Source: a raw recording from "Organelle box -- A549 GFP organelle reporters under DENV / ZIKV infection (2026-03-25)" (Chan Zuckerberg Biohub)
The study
Live A549 human lung adenocarcinoma cells, each well carrying one GFP-tagged organelle marker, are imaged in 3D on a spinning-disk confocal under four conditions: two uninfected wells, a dengue virus well and a Zika virus well.

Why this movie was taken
It is one of 9 dengue fields (well C1) with this marker, collected alongside 9 Zika fields and 18 uninfected fields; it was not chosen for what it shows. Left panel: GFP-tagged NPM1, a nucleolus marker, as the archive's maximum projection, which may not span the cells' whole depth; gamma 0.7, fixed contrast, brightest parts can saturate. Right panel: label-free phase of the same field, one plane. There are 4 frames, at 0, 6, 12 and 18 h after the first; filming began a few hours after virus was added, exact delay and dose not given. Scale 0.353 µm per pixel. No channel reports which cells are infected. Cells can move, divide or detach unseen between frames. Bleaching, drift and focus are uncorrected. Fields of one well may overlap and are not independent replicates.

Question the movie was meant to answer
Do the NPM1 signal and the cells' number, shape or appearance change over 18 h in a dengue-exposed well, and if so how, compared with uninfected and Zika wells?

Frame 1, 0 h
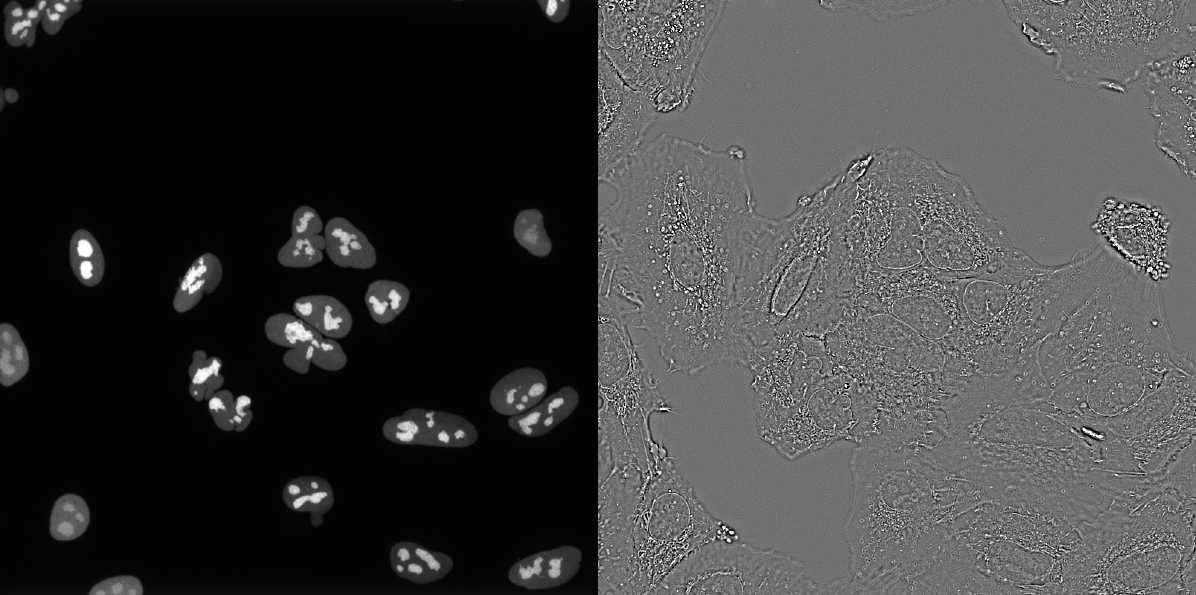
These A549 lung carcinoma cells make ribosomes in their nucleoli, where NPM1 concentrates in the granular component, a liquid-like layer held together by NPM1 pentamers, rRNA and arginine-rich proteins. NPM1 also exchanges with the nucleoplasm, so its partitioning reflects rRNA output and nucleolar stress. Dengue copies its RNA on ER membranes in the cytoplasm, but in other work its capsid protein enters nuclei and nucleoli [PMC11926096]. The experiment therefore asks whether exposure to the virus disturbs this compartment or the cells themselves.

Most nuclei now hold several irregular, sharply bounded NPM1 bodies above a weaker nucleoplasmic pool, consistent with active ribosome production. A few, including those at the left and lower left of the close-up, have paler nucleoli but a brighter nucleoplasm: their nucleoli are only about twice as bright as the nucleoplasm, against five- to ninefold in typical neighbours. Low tagged expression would dim both pools, so these nuclei partition NPM1 differently, through partial release or another nucleolar state. Several nuclei are deeply lobed or budded, probably reflecting the unstable genome of this tumour line or earlier faulty divisions; with no pre-virus frame, they cannot be assigned to dengue.

Phase shows flat, well-spread cells in islands with open substrate between them. One cell has retracted into a rough, granular body over a misshapen nucleus of the same pale type. Its nuclear outline is intact and its nucleoli persist, so it is not yet in open mitosis; it may be rounding up before division, merely poorly spread, or stressed.

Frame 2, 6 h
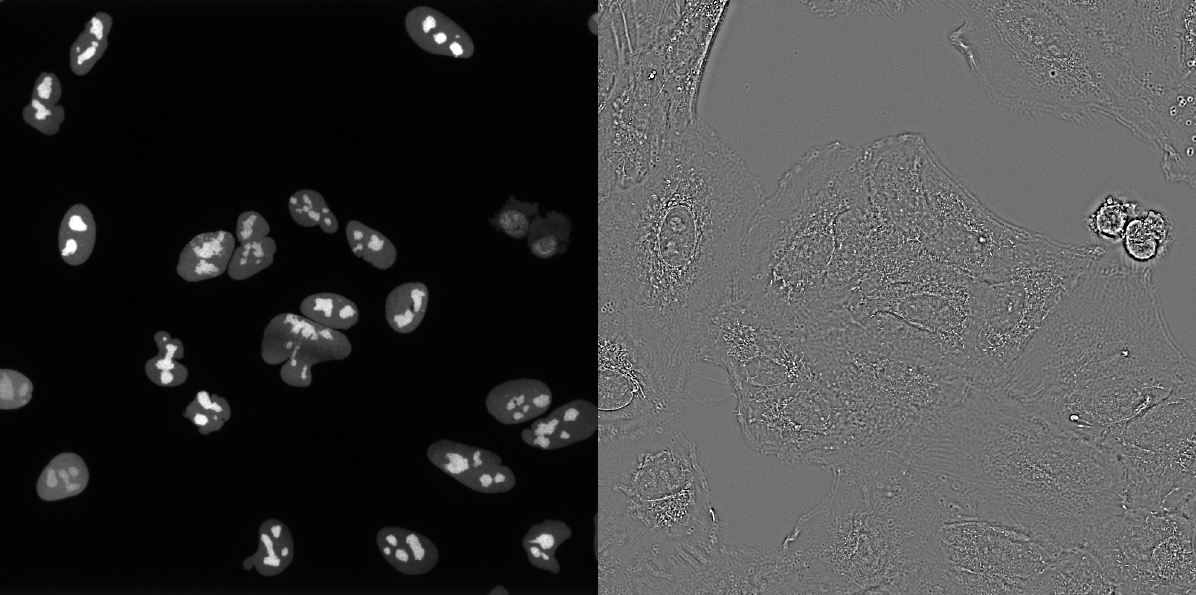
The cells keep their nucleoli intact over these six hours while they migrate and spread. Most nuclei still concentrate NPM1 in sharply bounded bodies, so there is no field-wide release of the kind expected from strong nucleolar stress. The pale nuclei at the left and lower left keep the same weak contrast, with nucleoli still about twice as bright as a bright nucleoplasm, which makes a stable difference between cells more likely than progressive release.

The narrow cell in the upper island has spread into a broad sheet. Its folded nucleus is now wide, and its NPM1 is split into coarse pieces with small satellites, probably through flattening and rearrangement of nucleoli. The large lobed nucleus has also widened.

Two small round cells now lie side by side where the retracted cell stood, so that cell has probably divided. Each daughter has a small nucleus filled with many fine NPM1 specks rather than a few nucleoli, and a haze of NPM1 in the cytoplasm. This fits the end of mitosis: daughters are reimporting NPM1 released at nuclear envelope breakdown and gathering it into prenucleolar bodies [PMC3347620], which later give way to nucleoli. The division itself fell between frames, and apoptotic rounding is a less likely alternative.

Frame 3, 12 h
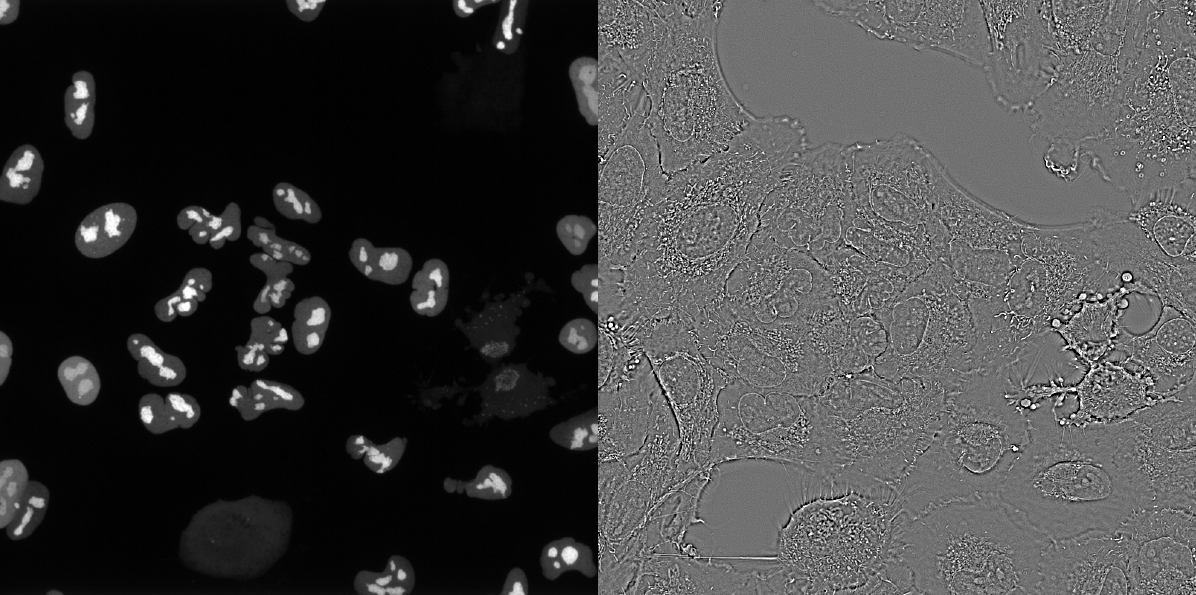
Most cells keep their nucleoli assembled while the population moves and crowds into the open substrate. More nuclei are now in the field, through division, migration or both, and NPM1 still forms bright, sharply bounded bodies in most. Several nuclei in the central island are smaller and deeply lobed, with nucleoli extending into the lobes. The large lobed nucleus is no longer recognisable and may have divided or folded unseen.

One large cell near the bottom has lost its nucleolar bodies and spread dim NPM1 through its volume. Its rounded outline with fine spikes, probably retraction fibres, favours mitosis, when kinase activity dismantles nucleoli. Two bright NPM1 points near a faintly darker central zone may be spindle poles, since NPM1 rejoins centrosomes in mitosis [PMC11312075], but no chromosome plate is clear.

Farther up, a joined pair of cells with blebbed edges and long processes is probably finishing another division. Each has a small ring or cluster of NPM1 at a reforming nucleus, a cytoplasmic haze and scattered bright NPM1 dots. The dots fit nucleolus-derived foci, cytoplasmic bodies that hold nucleolar proteins, NPM1 included, from late mitosis into G1 [PMC3347620]. The pair is unlikely to be the round daughters of 6 h, whose nuclei were already further reassembled; those have probably become two of the pale, smooth nuclei nearby. Death cannot be excluded from one frame, but nothing here requires it.

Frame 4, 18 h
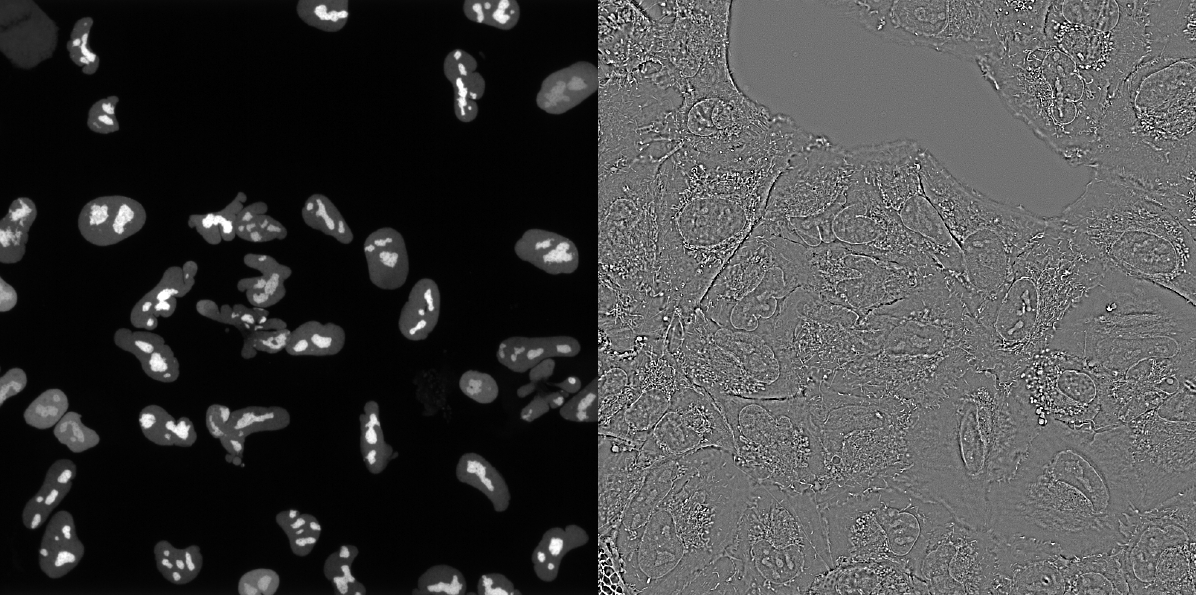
The population keeps dividing and spreading with its nucleoli assembled, so there is no field-wide NPM1 release by 18 h. The large cell with dispersed NPM1 is gone, and two similar nuclei with several compact nucleoli now flank its former site. They are probably its daughters, which strengthens the mitosis reading, though the division itself went unseen. Another cell, at the upper left corner, is now probably in metaphase: its NPM1 fills the whole cell and leaves a narrow dark bar, as expected where a chromosome plate excludes most of it. The lower pale nucleus on the left has been replaced by two touching pale nuclei, probably sisters that inherited the same weak nucleolar contrast. Cells have closed the lower gap in the layer.

The blebbed pair is no longer seen. Spread cells with assembled nucleoli occupy its place, so its daughters have probably re-formed nuclei and flattened, though they cannot be traced individually. A faint speckled NPM1 patch remains where one of its long processes lay, probably a cell fragment left behind; loss of one cell is possible but not shown.

Nuclei in the central island have grown longer lobes, and one has small NPM1-containing bodies at its edge, either micronuclei or nuclear buds. Near the former pair, one cell has a nucleus broken into several lobes or pieces around a dark centre, only some with nucleoli, within a faint NPM1 haze; a recent faulty division could produce this. Crowding, chromosome mis-segregation or infection could contribute; lobing alone cannot show which.

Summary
Nucleoli are liquid-like ribosome factories, and NPM1 stays concentrated in their granular component while rRNA production and binding continue. Dengue replicates in the cytoplasm, but in other work its capsid reaches nucleoli [PMC11926096], so the virus could disturb them. At 0 h most nuclei held sharply bounded NPM1 bodies, and a few had paler nucleoli in a brighter nucleoplasm. By 6 h cells had spread without field-wide NPM1 release, and a retracted cell had been replaced by two round cells with speckled nuclei and cytoplasmic NPM1, probably newborn daughters. By 12 h the layer was crowding; one large cell had dispersed its NPM1, probably in mitosis, and a second, blebbed pair was probably leaving mitosis, with cytoplasmic NPM1 foci. By 18 h the dispersed cell had been replaced by two nuclei with compact nucleoli, the pair had given way to spread cells, and another cell was in metaphase. Nuclei in the field rose from roughly 22 to more than 35, probably through division and migration, and several in the central island became deeply lobed.

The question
This movie answers it partly. NPM1 stays nucleolar in most cells in all four frames: the typical nucleolus-to-nucleoplasm contrast holds at about 6.5-fold. Cell number and coverage rise, most clearly at 12 and 18 h, and no death is established. Nuclear lobing looks more marked at 12 and 18 h, though several nuclei were lobed at 0 h. In the five other fields compared (two uninfected, two dengue, one Zika), nuclei also multiply and nucleolar contrast stays in the same range. Lobed nuclei, pale nuclei and hazy, speckled daughter pairs occur without virus too; in one uninfected field a blebbed pair like that of 12 h had become two ordinary nuclei six hours later. No dengue-specific change in NPM1 or cell number is evident, but fields are few, start at different densities and share wells, no channel shows infection and the dose is unknown. A small infected fraction could be missed.

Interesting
1. Pale nuclei persist on the left from 0 to 12 h, and two touching pale nuclei lie there at 18 h, probably sisters. Their nucleoplasm is brighter than in neighbours, which argues against low tagged expression and for a heritable difference in NPM1 partitioning, such as lower rRNA output, altered NPM1 modification or excess tagged protein. Confidence is high for the difference, moderate for ancestry. Frequent imaging with total NPM1 and nascent rRNA staining would separate these.

2. Central-island nuclei become more lobed while their nucleoli remain bright and extend into lobes; small NPM1-containing bodies and one multi-piece nucleus appear at 18 h. Crowding, mis-segregation or altered lamina could be responsible. Lobed nuclei in uninfected wells mean dengue is not needed. I am fairly sure of the lobing, unsure of its cause. Lamin and DNA imaging at matched densities, with viral antigen staining, would test it.

3. The pairs at 6 and 12 h catch nucleoli being rebuilt: cytoplasmic foci and rings around new nuclei in one, nuclear specks in the other, probably two divisions caught at different stages. Confidence is good for mitotic exit, low for each lineage; delayed or failed exit remains possible. Minute-scale imaging with a chromatin marker and a caspase reporter would time reassembly and show whether infection slows it.

